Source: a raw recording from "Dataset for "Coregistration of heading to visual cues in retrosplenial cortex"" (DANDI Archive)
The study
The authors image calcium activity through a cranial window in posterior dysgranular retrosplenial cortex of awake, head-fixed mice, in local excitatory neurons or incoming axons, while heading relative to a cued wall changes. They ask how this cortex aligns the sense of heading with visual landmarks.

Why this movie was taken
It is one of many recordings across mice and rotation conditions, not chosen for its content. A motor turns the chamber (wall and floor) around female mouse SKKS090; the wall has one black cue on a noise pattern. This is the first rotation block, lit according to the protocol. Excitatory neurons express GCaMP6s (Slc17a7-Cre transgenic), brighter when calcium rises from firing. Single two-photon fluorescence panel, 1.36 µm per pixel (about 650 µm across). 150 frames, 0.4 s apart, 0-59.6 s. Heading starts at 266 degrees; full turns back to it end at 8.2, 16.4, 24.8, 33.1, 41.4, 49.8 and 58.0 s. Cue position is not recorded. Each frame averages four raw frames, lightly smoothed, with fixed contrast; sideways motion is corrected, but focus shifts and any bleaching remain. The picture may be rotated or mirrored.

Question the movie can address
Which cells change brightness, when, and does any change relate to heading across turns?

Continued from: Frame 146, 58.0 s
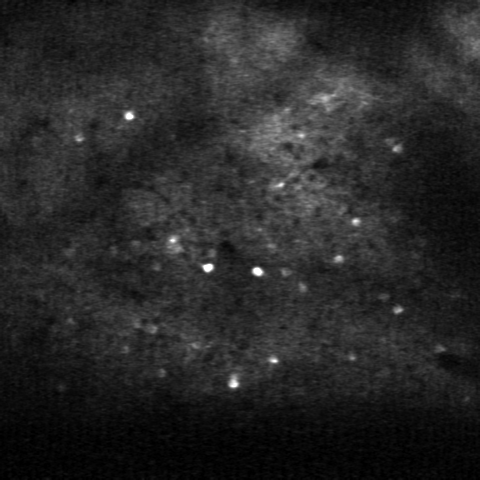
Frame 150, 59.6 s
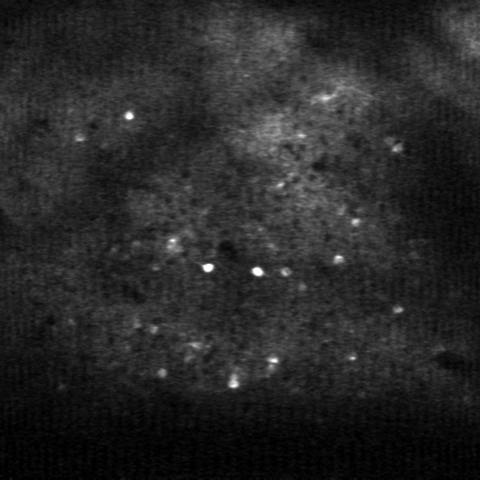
The excitatory population changes little as turn eight begins, until a small coordinated brightening in the last frame. At 59.6 s, 1.6 s into the turn, the central neuron's faint right-hand neighbour brightens into a ring, a cell farther right strengthens, and several lower-margin cells, including the upper member of the lower-edge pair, become slightly clearer together. A slight depth shift is possible, but the change is far smaller than the starts at 8.0, 24.4, 38.8 and 49.2 s, the neuropil hardly brightens, and with no later frame it cannot be told from chance. The intense central cells are at the display limit and do not help.

In the upper bright neuropil, a curved process, probably a dendrite, sharpens by 58.8 s and persists; calcium entry or a small tilt into the plane could do this. The lower of the two lit neuropil sources wavers with no clear trend, so its window cannot be said to end here.

The elongated cell above the left-hand cluster, lit near this phase in turn seven, stays dark. Across the block no cell repeats cleanly enough with heading to be called tuned by eye. The neuropil source's loose timing and the lower-edge pair's early-turn brightening are both entangled with brain shifts, and the central neuron's long bright episode spans every heading.

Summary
Excitatory neurons here combine visual landmarks with a heading signal that, in other work, reaches retrosplenial cortex largely through the anterior thalamus (PMC10932540). Spikes admit calcium, and GCaMP6s brightens, then fades over a second or more. As the chamber made seven turns, many neurons lit up at different times. An upper-right neuron was intense from 14.8 s through the end of turn two, then faded during turn three. An elongated neuron and its process, probably a dendrite, lit at about 26 s and again at 40.8 s. A central neuron rose at 36–39 s, stayed bright for more than a full turn, faded, and rose again at 55–57 s. A cell beside the vessel-like gap was bright almost throughout but dimmed at 44–49 s. Cutting across this, four episodes began within a second or so, at about 8.0, 24.4, 38.8 and 49.2 s, with a weaker one at 18.0 s. Each time the neuropil brightened by about 15–27 percent, one set of cells gave way to another in a similar order, and the picture relaxed over several seconds. The brain probably moved in depth by micrometres, perhaps with a shared rise in activity. Not every brightening was therefore firing.

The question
Partly. The movie shows which cells change and when, but not convincingly that any of them follows heading. Of 70 bright sources tested for repeats across turns, seven passed a 5 percent test, where three or four would by chance. Six of those peak within about 2 s of the turn's start, when several depth episodes fall, and the neuropil's own pattern change passes the same test. The main neuropil source was lit in every turn, but anywhere from 1 to 8 s into it, and went dark in each large episode. The 17.6 and 59.6 s frames argue against simple tuning in some cells: headings differ by only about 20 degrees, yet the upper-right neuron is intense only in the first and the central neuron only in the second. Unrecorded cue position prevents separating visual from heading responses.

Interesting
1. The elongated neuron lit twice, each time one to two seconds after a depth episode began, yet not after those at 8.0 and 49.2 s. Its process faded while its cell body still looked intense. Fast clearance in a thin dendrite could explain that, but the cell body was at the display limit, so the order is unproven. Imaging with unclipped contrast and a calcium-independent red label would test it.

2. Three of the four large episodes began 0.2–0.6 s before a turn closed, but the fourth began 2.6 s before, and none marked the close at 33.1 or 58.0 s. Another recording from this mouse shows similar field-wide rises, 1.5–3 s before turns closed. In other head-fixed mice, running brings axial shifts of several micrometres (PMC7318612), so she may run or adjust posture. The episodes are secure; their cause and their link to turning are tentative. Body video, a treadmill encoder and a static red marker would test this.

3. The central neuron and its right-hand neighbour seem to trade dominance: the neighbour is brighter at 17.6 and 27.2 s, the central neuron at 41.6 and 59.6 s. But both are intense at 37.6–41 s and both are dim near 54 s, so mutual suppression is not needed; separate inputs or slow state changes would do. Confidence is low. Longer depth-corrected recordings, then paired stimulation, would test it.

